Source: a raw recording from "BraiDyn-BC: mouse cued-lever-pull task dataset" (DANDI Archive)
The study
The collection combines cortex-wide calcium imaging with behavioural measurements while 25 water-restricted, head-fixed mice learn, over 15 sessions, to pull a lever with the right forelimb within 1 s of a tone and hold it for water. It was made to relate cortical activity to movement and learning.

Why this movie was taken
It is one excerpt of many, not chosen for its content: training day 8, awake male VG1-GC#48 (VGluT1-Cre::Ai162, 185 days). GCaMP6s in excitatory neurons reports population calcium, not single cells, through intact skull. Olfactory bulbs top, visual cortex bottom, left hemisphere left. Left panel: blue-excited fluorescence, fixed contrast, gamma 0.8. Right: blue minus violet dF/F against each pixel's 25th percentile in the clip, -4.3% (black) to +28.6% (white); some vessel signal may remain. Each of 199 frames averages 9 raw frames (about 0.3 s), 0 to 59.4 s, so fast events blur. Spatial scale not recorded. Tones (0.2 s) with too short a pull: 8.2, 20.6, 24.2, 28.8, 32.5, 36.6 s; missed: 3.9, 11.8, 16.1, 40.1, 45.1, 49.3, 53.8, 58.6 s. No water drops listed. Licks accompany each pull, plus 4.0-4.3 and 45.5 s. Load-sensor movement is also logged (2 s means).

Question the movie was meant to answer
Does cortical activity change around tones, pulls, licks and body movement, where, and when?

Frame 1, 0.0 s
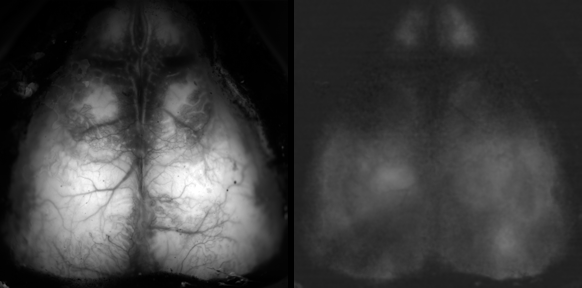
The system is the dorsal cortex of an awake mouse. Excitatory VGluT1 neurons carry GCaMP6s, which brightens when firing lets calcium into their cell bodies, dendrites and axons, so each pixel sums many cells and much neuropil. Behind the olfactory bulbs lie frontal and motor cortex, then somatosensory cortex, with retrosplenial cortex along the midline and visual cortex at the back. Raw brightness mainly maps indicator expression, bone and vessels; dF/F reports activity. Because motor pathways cross, left forelimb motor and sensory cortex should serve the right-limb pull, while licking and posture usually engage both hemispheres. The experiment asks how tones, pulls, licks and body movement each change this activity.

The first tone is still 3.9 s away, yet the cortex is not silent. The left hemisphere holds a compact active patch beside the midline, probably hindlimb or trunk somatosensory cortex, without an equally strong partner on the right. Right parietal and lateral cortex is diffusely raised, with a small focus in posterior, probably visual, cortex. Both bulbs are active, perhaps with sniffing, while frontal motor cortex sits near baseline. This uneven pattern fits spontaneous activity or a small postural adjustment; one frame cannot separate them.

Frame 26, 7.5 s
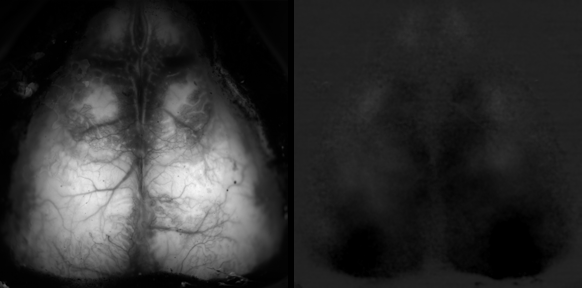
Excitatory populations are already cycling through large bilateral patterns before the first tone, then surge across the whole dorsal cortex as the tone is missed but licks occur. At 2.4-2.7 s both anterolateral frontal areas are strongly active, with lateral, probably face or whisker, somatosensory cortex, while medial parietal cortex stays low. By 3.6 s both visual cortices have joined. None of this can be a response to the tone at 3.9 s; shared spontaneous drive or preparation for the licks is possible.

From 3.9 to 4.8 s activity spreads almost everywhere, reaching about 15-18% in the medial somatosensory patches, with licks at 4.0-4.3 s, no listed pull and average body movement. The midline sinus and its tributary veins brighten sharply at 4.2 s, a branching pattern that neurons do not form. Frontal cortex fades first and is below baseline by 5.1-5.4 s, while somatosensory cortex and the bulbs outlast it. Sound, licking and arousal could each contribute. By 6.3 s most of the cortex has quieted, and at 7.5 s visual cortex is lowest, below its baseline.

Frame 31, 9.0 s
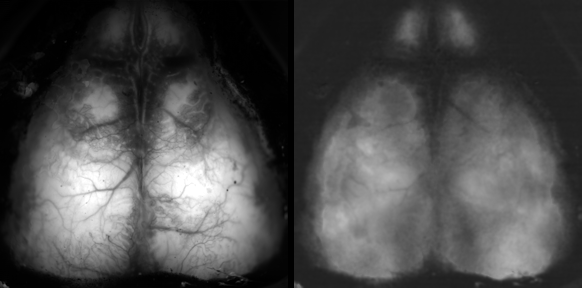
Around the 8.2 s tone and its too-short pull with licks, excitatory populations across the dorsal cortex shift from quiet to widespread activity. Retrosplenial cortex begins a weak rise at 7.8 s, before the tone, so that part cannot be a response to it. By 8.4-8.7 s both somatosensory cortices and, more weakly, frontal motor cortex are climbing while visual cortex stays low; visual cortex joins by 9.0 s and the bulbs strengthen. This order suggests movement and its sensory feedback first, then a broader, probably arousal-related drive, though tone, pull and licking overlap too closely to separate. Parts of left motor and somatosensory cortex are somewhat stronger, as a right-limb pull would predict, but bilateral recruitment dominates.

The midline sinus and its tributary veins brighten at 8.4-8.7 s, then fade, as they did with the licks at 4.2 s. The vessel pattern does not shift sideways measurably, so a brief change in venous blood during licking or straining is likelier than lateral brain motion, left over after violet subtraction.

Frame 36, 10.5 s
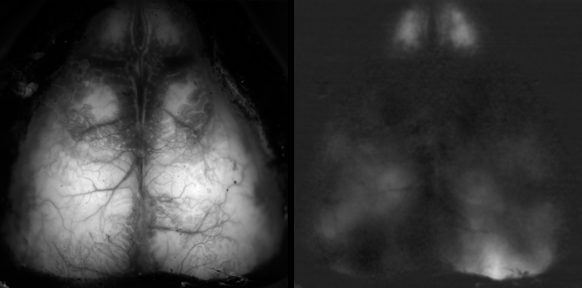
The cortex-wide activation peaks at about 9.3 s, roughly 1 s after the tone, then collapses in sequence from front to back. Frontal motor cortex fades first and is near baseline by 10.2 s, while medial somatosensory patches in both hemispheres outlast it and remain faintly active at 10.5 s. Because GCaMP6s dims slowly after firing stops, frontal firing had probably dropped before its signal disappeared. This order fits a brief motor command followed by longer body feedback, but the lick-related surge at 4.2 s ended the same way without a listed pull, so it need not be specific to the forelimb.

Right posterior, probably visual, cortex becomes strongest at 9.3 s and holds a focus at its rear margin at 10.5 s, when left visual cortex has fallen low. The small focus there at 0.0 s makes task-specific drive less likely; one-sided visual input or local spontaneous activity are possible, and edge-related blood signal cannot be excluded. The bulbs peak slightly later than cortex, at 9.6 s, and decline more slowly, perhaps with sniffing that continues after the movement.

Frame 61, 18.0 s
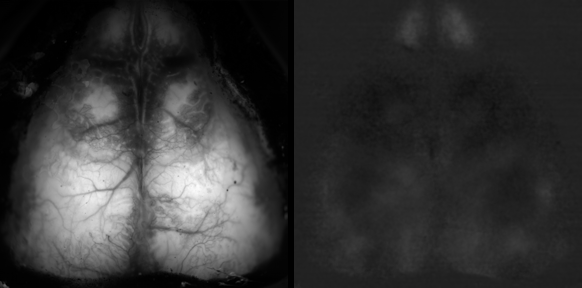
Excitatory populations stay mostly weak and regionally patterned through two missed tones (11.8 and 16.1 s) with no licks and little body movement, and the surges seen at 4.2 and 8.2 s do not recur. At 12.9 s medial somatosensory cortex is below baseline on both sides while visual cortex rises. The surges therefore probably went with movement, licking or engagement rather than sound alone; in another mouse task, widespread bilateral activity likewise appeared on movement trials and was absent without movement (PMC8324299). Small auditory responses could be missed.

By 14.4 s retrosplenial and adjoining medial frontal cortex are active along the midline, with posterior visual or parietal cortex, while medial somatosensory cortex stays low; a spontaneous shift during quiet wakefulness is likely. Somatosensory cortex recovers by about 15 s. Left visual cortex then bursts at 15.9 s, to about 13%, around the second tone, and is below baseline by 17.1 s; its timing and one-sidedness leave the cause open. A brief, weak rise crosses most of the cortex at 17.4 s, over 1 s after that tone. The bulbs, low since about 14 s, recover just after it, and cortex is nearly quiet at 18.0 s.

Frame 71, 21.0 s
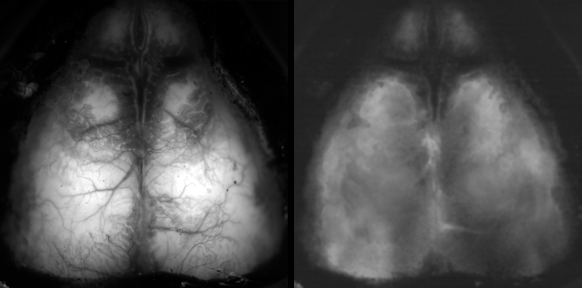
Excitatory populations across both hemispheres surge again with the second too-short pull, and this time frontal motor cortex leads. From a patchy state at 20.4 s, frontal cortex jumps to about 15% by 20.7 s, when the medial somatosensory patches are only at about 5%; by 21.0 s nearly all dorsal cortex is active, including lateral, probably face and forelimb, cortex. At the first pull frontal cortex had risen more weakly than somatosensory cortex, so the order is not fixed. Two pulls with surges, one surge with licks alone and two intervening misses without one strengthen the link to movement, licking or engagement. Left posterior visual cortex now exceeds right, reversing the asymmetry at 9.3 s, so neither side bias looks task-specific. Midline and tributary veins brighten again, as they did at 4.2 and 8.4 s.

Earlier, anterolateral frontal cortex rises on both sides at 18.9 s and fades by 19.5 s, when both visual cortices dip. Medial frontal and retrosplenial cortex are weakly active at 20.1 s, before the tone, which suggests spontaneous network activity or perhaps preparation. Lateral temporal patches join at 20.4 s; averaging may just include the tone, so an early auditory contribution is possible but unproven.

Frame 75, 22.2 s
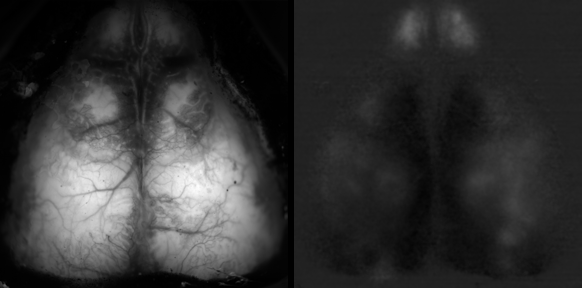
The excitatory surge that accompanied the pull is switching off, in the same front-to-back order as the earlier collapses. At 21.3 s most of both hemispheres is still active. Midline cortex and then frontal motor cortex fall fastest, while medial somatosensory patches stand out at 21.6 s and faintly persist at 22.2 s. Body feedback may prolong the somatosensory signal, but the surge with licks alone ended similarly, so a forelimb command is not needed to explain it. The right patch is the stronger, so a simple crossed response to the right-limb pull is unlikely; trunk or hindlimb posture may contribute.

A small right posterior focus, probably in or beside visual cortex, emerges at 21.9 s, near where one lingered after the first pull. By 22.2 s medial frontal and retrosplenial cortex lie below baseline, perhaps because firing is reduced, though a delayed rise in blood volume could deepen the dip. The bulbs peak at 21.6-21.9 s, after cortex, possibly with sniffing.

The venous brightening has nearly gone by 21.3 s. It coincided closely with the licks and pull, and the vessels did not measurably shift, so a fast venous change during the effort is plausible.

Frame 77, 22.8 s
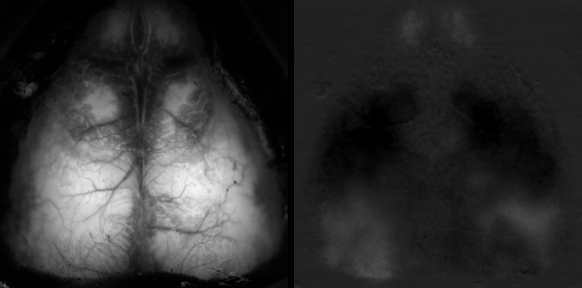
Excitatory activity sinks below baseline as the pull-related surge ends, then shifts toward the back of the cortex. At 22.5 s most of both hemispheres is low, leaving only a weak right medial somatosensory patch; right visual cortex is also low and its earlier focus has gone, so that focus was brief. By 22.8 s frontal motor and anterolateral, probably face and forelimb, cortex are deeply depressed on both sides, while left visual cortex and a right posterolateral band, probably higher visual or neighbouring temporal cortex, rise.

The deepest dip lies where the surge was strongest, which fits reduced firing after movement or a delayed, incompletely corrected blood response. The rapid posterior rebound suggests that neural drive is changing too. It comes 1.4 s before the next tone, so spontaneous activity or visual input is likelier than a cue response. Medial frontal cortex beside the midline recovers toward baseline, while the bulbs keep fading.

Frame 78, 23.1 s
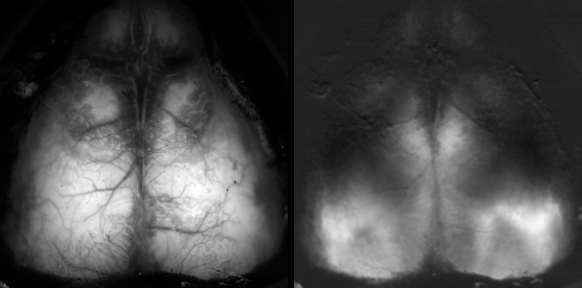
Excitatory populations in the posterior and midline cortex switch on together within about 0.3 s. The right posterolateral band strengthens sharply and, with a medial strip, curves around a less active centre. Left posterior cortex also surrounds a weaker core. This layout suggests higher visual areas are driven more strongly than primary visual cortex, though area borders are not marked. Retrosplenial and medial frontal cortex join on both sides, while lateral somatosensory cortex stays low and frontal motor cortex recovers only weakly.

The midline-posterior pairing recalls 14.4 s but is much stronger, and it comes about 1.1 s before the next tone with no listed pull or lick. The load sensor is near its lowest over 22-24 s, one tenth of the session average, so vigorous body movement is unlikely; a small eye or face movement, an arousal shift, visual input or spontaneous network activity could drive it. Veins now stand dark against active tissue, so this is mainly neural rather than a vessel artefact. Faint relief along vessel and bone edges goes with a real but very slight shift of the brain image. The bulbs fade further.

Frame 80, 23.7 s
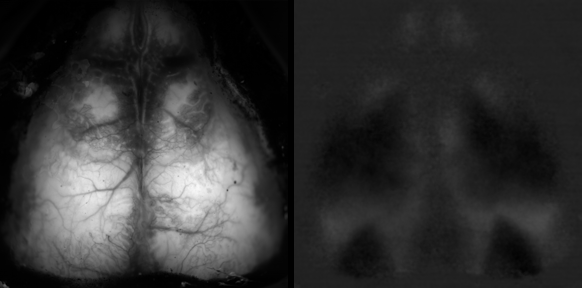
The posterior and midline burst ends within about 0.6 s, and excitatory activity passes briefly through frontal cortex before most of the cortex goes quiet. At 23.4 s, higher visual and retrosplenial cortex are already fading as paired anterolateral frontal patches peak; these are nearly gone by 23.7 s. The next tone is still 0.5 s away, so none of this is a cue response. A similar frontal pulse followed by a visual dip occurred at 18.9-19.5 s, which favours a recurring spontaneous network sequence, though preparation or an unlisted face movement could also drive it.

By 23.7 s the less active posterior cores have become sharply bounded wedges below baseline in both hemispheres. Their shape and mirror symmetry strengthen the identification as primary visual cortex, with surrounding higher visual areas still weakly active. Somatosensory cortex is also deeply low. Such area-matched borders suggest reduced firing, although local blood changes could deepen the dip. Vessel-edge relief has disappeared, so any brain motion has probably settled.

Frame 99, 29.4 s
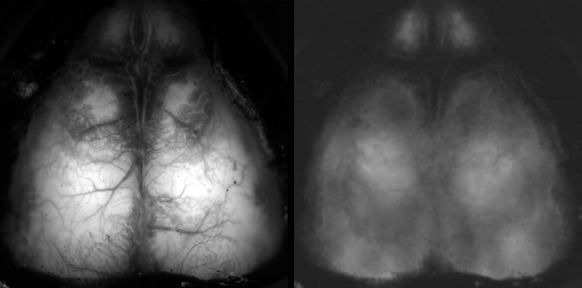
Excitatory populations run through two more pull-related surges, so all four too-short pulls so far coincide with broad activation. About 0.4 s after the 24.2 s tone, activity is modest and led by medial somatosensory patches. By 25.5 s these patches and the lateral cortex are strong while frontal and midline cortex are low. By 26.4 s most cortex is below baseline except the medial patches, stronger on the right, repeating the outlasting, possibly body-feedback signal. Venous brightening is strongest at 24.6 s, during the pull and licks, and has gone by 25.5 s.

A right posterior focus follows a third pull, with a weaker left partner. Its recurrence makes a pull-linked visual or arousal component more plausible.

Anterolateral frontal cortex pulses on both sides to about 12% at 28.2 s, is fading by 28.5 s and is back at baseline when the 28.8 s tone sounds, so any preparation was not sustained; a spontaneous pulse is as likely. By 29.4 s both hemispheres are active, strongest in somatosensory cortex.

The bulbs rise with both pulls, peak about 0.3-0.6 s after cortex and fade between; sniffing or licking probably links them to engagement.

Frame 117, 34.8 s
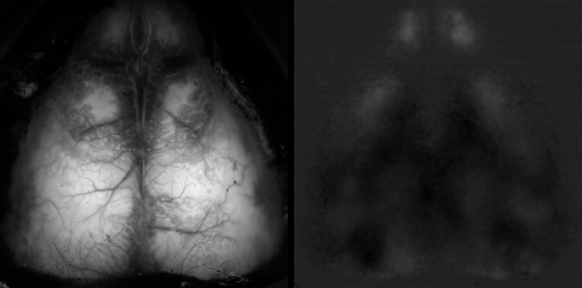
Excitatory populations complete one pull-related cycle and run through another, so all five too-short pulls so far coincide with a broad surge. After the 28.8 s pull, frontal motor cortex is already below baseline by 30.3 s, while right posterior, probably visual, cortex outlasts it into 31.2 s. Medial somatosensory cortex then climbs slowly to about 5% by 32.1 s, before the next tone, so part of the following rise is not evoked by it.

About 0.5 s after the 32.5 s tone, both somatosensory cortices lead, the left slightly stronger as a right-limb pull would predict, while visual cortex lags. By 33.9 s frontal cortex is fading, and medial somatosensory patches and both posterior cortices are strong. This late posterior phase, about 1.5 s after both tones, suggests arousal or visual input following movement; being bilateral this time, it is not a fixed right-sided response. Weak venous brightening again accompanies the licks and pull.

By 34.8 s most cortex is depressed, including both probable primary visual areas, while anterolateral frontal cortex is weakly active. This frontal-visual opposition recurs 1.8 s before the next tone, favouring a spontaneous sequence. The bulbs again follow the pulls.

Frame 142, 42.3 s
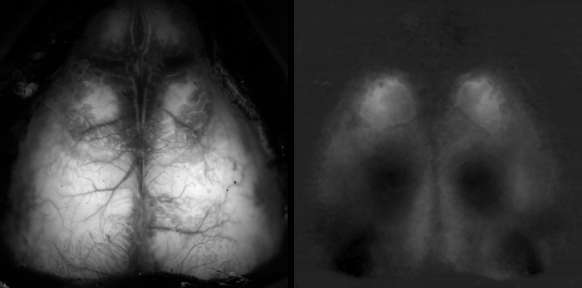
Excitatory populations surge with the sixth too-short pull, then move into a very different state after a missed tone. About 0.6 s after the 36.6 s tone, nearly all dorsal cortex is active. By 38.4 s frontal motor cortex is below baseline while the right medial somatosensory patch lingers, so all six pulls share the broad surge. Posterior cortex reactivates on both sides at 39.3 s without a listed pull, as body movement stays modest, and left visual cortex is still strong at 39.9 s, essentially before the 40.1 s tone. The bulbs follow this second rise, so they do not need a pull. By 41.1 s most cortex is low, with right visual cortex lowest.

At 41.4 s, over 1 s after the missed tone, both anterolateral frontal areas pulse to about 15% and halve within 0.3 s; no pull or lick follows. At 42.3 s they are active again with retrosplenial strips, while the medial somatosensory patches are selectively depressed with probable primary visual cortex. This resembles 14.4 s, with stronger frontal drive. The load sensor is very low, so reduced body feedback during stillness fits, as does a spontaneous network shift. The crisp frontal outlines follow vessel and bone edges, so they need not be area borders.

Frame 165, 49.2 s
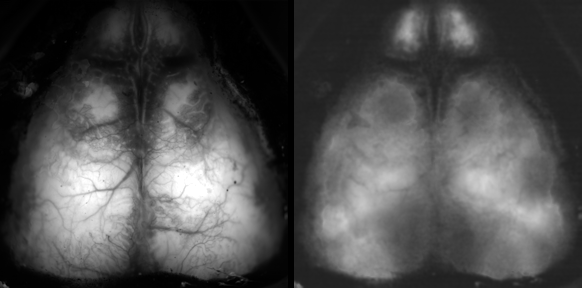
Excitatory populations across both hemispheres build a strong surge without a listed pull or lick, as the mouse makes its largest body movement of the clip: the load sensor averages 3.3 times its session mean over 48-50 s. Both somatosensory cortices and the bulbs are already active at 48.0 s. By 49.2 s activity is widespread and strongest in the medial somatosensory patches and posterolateral, probably higher visual, bands. The rise began at about 47.7 s, over 1 s before the 49.3 s tone, so it cannot be a response to it. Body movement with arousal and sniffing is the likely cause, and the medial patches suit trunk or hindlimb feedback. Frontal motor cortex is only moderately active, favouring body feedback or arousal over a forelimb command.

Earlier, the midline-posterior pattern at 43.5 s is stronger on the right. At 45.6 s, just after the missed tone and lick, lateral, probably face, somatosensory cortex rises on both sides with the bulbs, which fits orofacial activity, though sound or arousal may contribute. By 46.8 s retrosplenial and frontal cortex again oppose low medial somatosensory and visual cortex, supporting a recurring network state.

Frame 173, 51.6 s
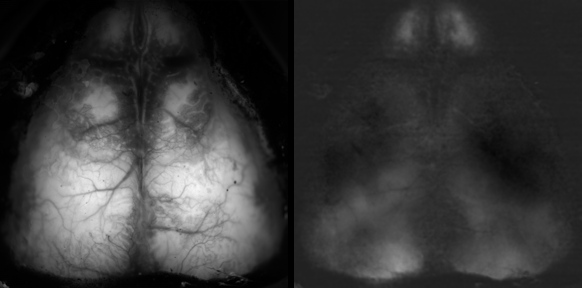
Excitatory activity completes the movement-related surge, which shifts backward and peaks in visual cortex before ending in the front-to-back order seen after pulls. Both posterior cortices, probably including primary visual areas, reach about 27% by 50.1 s while retrosplenial cortex stays comparatively low. Body movement remains high, 1.5 times the session mean over 50-52 s. Because the rise predates the missed 49.3 s tone, the tone may have amplified it but did not start it; arousal or visual input during the movement is likely. The midline sinus does not brighten although this movement is the largest recorded, so venous brightening goes with licks or pulls rather than with the strength of body movement.

Frontal cortex fades by 50.7 s, while both medial somatosensory patches and left posterior visual cortex persist. This sequence without a listed pull again argues against a forelimb command followed by feedback; it may be how broad activations generally end. At 51.3-51.6 s a zone below baseline spreads from right frontal into right lateral somatosensory cortex, suggesting reduced firing, perhaps with residual blood signal. The bulbs fall steeply between 51.3 and 51.6 s, while left visual cortex stays active longest.

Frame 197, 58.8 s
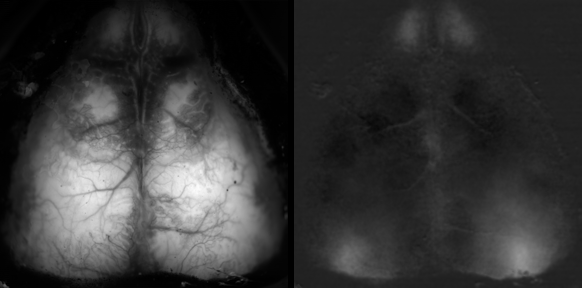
Excitatory populations still cycle between somatomotor and visual cortex, with no listed pull or lick and little body movement. Medial somatosensory cortex begins to rise at 53.1 s and reaches about 9-11% by 53.7 s, so the activity still present at 54.0 s, with frontal cortex, began before the missed 53.8 s tone and is not a response to it. It is far weaker than the pull-related surges and declines after the tone, leaving visual cortex below baseline at 54.3 s.

Activity then moves backward: left visual cortex leads at 55.2 s with separate right posterolateral foci, and both sides are active by 56.4 s. Anterolateral frontal cortex pulses three times, at 57.0, 57.6 and 57.9 s, the last reaching about 18% with broad activation, still 0.7 s before the next tone, so these pulses are spontaneous or preparatory. Small paired posterior foci are present from 57.9 s, also before the tone. By 58.8 s, just after that missed tone, frontal cortex is slightly below baseline and the foci, stronger on the right, are growing; strong frontal activity evidently does not guarantee a pull. Faint veins stand out, possibly because surrounding tissue has dimmed.

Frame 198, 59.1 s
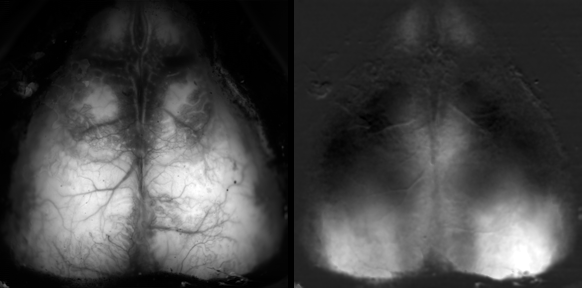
Excitatory populations throughout visual cortex switch on in both hemispheres within about 0.3 s. The small posterior foci present since 57.9 s were evidently its nucleus: activity now fills broad posterior fields with a fairly sharp medial border, strongest on the right. At 23.1 s higher visual areas surrounded a weaker core; here the order is reversed, since probable primary visual cortex reaches about 27% on the right and 17% on the left, well above the neighbouring higher areas. Retrosplenial and medial frontal cortex rise along the midline, while lateral frontal and somatosensory cortex stay low and the bulbs fade.

The burst comes about 0.5 s after the missed 58.6 s tone, so tone-triggered arousal or a cross-modal response could have amplified foci that were already there. Visual cortex was low at a similar delay after several other tones, however, and a similar midline-posterior pattern arose without one at 23.1 s, so a spontaneous state shift or visual input remains plausible. Such speed favours neural drive over blood flow. Renewed vessel- and bone-edge relief goes with a real, very slight shift of the brain image, as at 23.1 s, perhaps from a small movement; whole-body movement is low.

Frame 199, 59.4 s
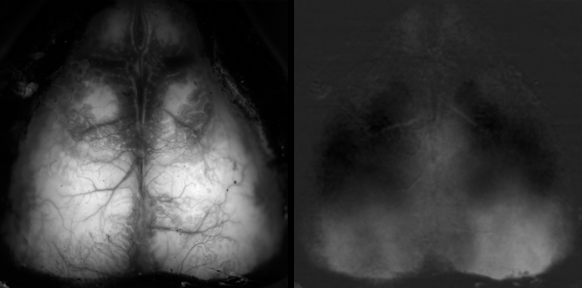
Excitatory populations in visual cortex fall silent almost as suddenly as they were recruited: about 0.8 s after the missed tone, the posterior signal has lost roughly half its rise on both sides. GCaMP6s dims slowly, so firing probably dropped sharply soon after 59.1 s, making this a brief synchronized burst rather than sustained visual drive. Slight brain motion at the peak may have exaggerated the change, since vessel- and bone-edge relief now largely disappears.

Right visual cortex remains stronger and keeps its sharp medial border, while left visual cortex fades unevenly around a weaker core. Retrosplenial and medial frontal cortex dim too, which suggests they share the drive. Lateral frontal and somatosensory cortex stay below baseline on both sides, so the burst neither spreads forward nor engages forelimb cortex. That fits the missed pull, but the similar untriggered burst at 23.1 s still leaves tone-evoked arousal and a spontaneous state shift unresolved.

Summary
Dorsal cortex in this awake mouse moves continually between bilateral excitatory states, which GCaMP6s reports as summed calcium from cell bodies and neuropil. At 0.0 s, before any tone, somatosensory cortex and the olfactory bulbs are already active; by 18.0 s cortex is nearly quiet.

All six too-short pulls, around tones at 8.2, 20.6, 24.2, 28.8, 32.5 and 36.6 s, coincide with broad surges in both hemispheres. A comparable surge at 3.9-4.8 s comes with a missed tone and licks but no listed pull. The largest, from 47.7 s, has neither pull nor lick; it becomes intense in visual cortex by 50.1 s, during the strongest body movement of the clip (3.3 times the session mean). Frontal activity fades first in all of them, while medial somatosensory or posterior cortex lasts longer. The bulbs follow cortex by about 0.3-0.6 s. Surges are therefore not specific to pulling and probably combine movement, sensory feedback and arousal.

Between surges, activity shifts among frontal, midline, somatosensory and visual networks. Brief bilateral frontal pulses occur at 2.7, 28.2, 41.4, 57.0 and 57.9 s, and posterior bursts at 23.1 and 59.1 s, all with little recorded body movement apart from the 28.2 s pulse, whose 2 s load mean also includes the next pull.

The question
The movie answers this partly. Activity clearly rises around pulls, on both sides, within about 0.5 s of the tone, and peaks about 0.5-1.3 s after it. It follows body movement closely: mean cortical activity and the load sensor rise and fall together across 2 s intervals (rank correlation 0.76, and 0.81 and 0.85 in two other sessions of this mouse), most clearly in somatosensory cortex. Tone, pull and licks overlap, so their contributions cannot be separated. Left forelimb cortex is slightly stronger than right in only four of six pulls. Missed tones alone evoke nothing consistent: somatosensory cortex is low at 12.9 s, activity at 54.0 s began before its tone, and the foci that grew into the 59.1 s burst also preceded theirs. Lateral somatosensory and bulb activity at 45.6 s fits licking, but one event is weak evidence. Averaging hides fast onsets. Venous brightening at 4.2, 8.4, 20.7, 24.6, 33.0 and 36.9 s goes with licks or pulls, without sideways brain shift and not with the largest body movement, so it probably reflects venous blood.

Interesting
1. Primary and higher visual areas separate: higher areas dominate at 23.1 s and surround sharply bounded low wedges at 23.7 s, whereas probable primary visual cortex dominates at 59.1 s. They may receive separate internal or arousal-related drives. Brief, large bilateral events of abnormal origin occur in some GCaMP6 lines, though mostly further forward (PMC5604087), and slight image shifts accompany both bursts. Confidence is moderate for the pattern, low for its cause. Retinotopic mapping, pupil tracking, electrodes and recording in darkness would test this.

2. Midline and frontal cortex rise while medial somatosensory cortex is low at 14.4, 42.3 and 46.8 s, each with load at 0.2-0.3 of its mean. This may be a recurring quiet-wakefulness network. Confidence is moderate for the pattern, low for its cause. Clustering states across sessions against face video and load, with a separate blood-volume measurement, would test whether it is neural and depends on stillness.

3. Medial somatosensory patches outlast frontal activity after pulls (10.5, 22.2, 26.4 and 38.4 s), after licks alone (5.1 s) and after body movement (50.7 s). They could carry trunk or hindlimb feedback, or simply follow a general way that broad activations end. Confidence is high for persistence, low for feedback. Somatotopic mapping, passive limb movement and faster recordings aligned to body motion could distinguish these.

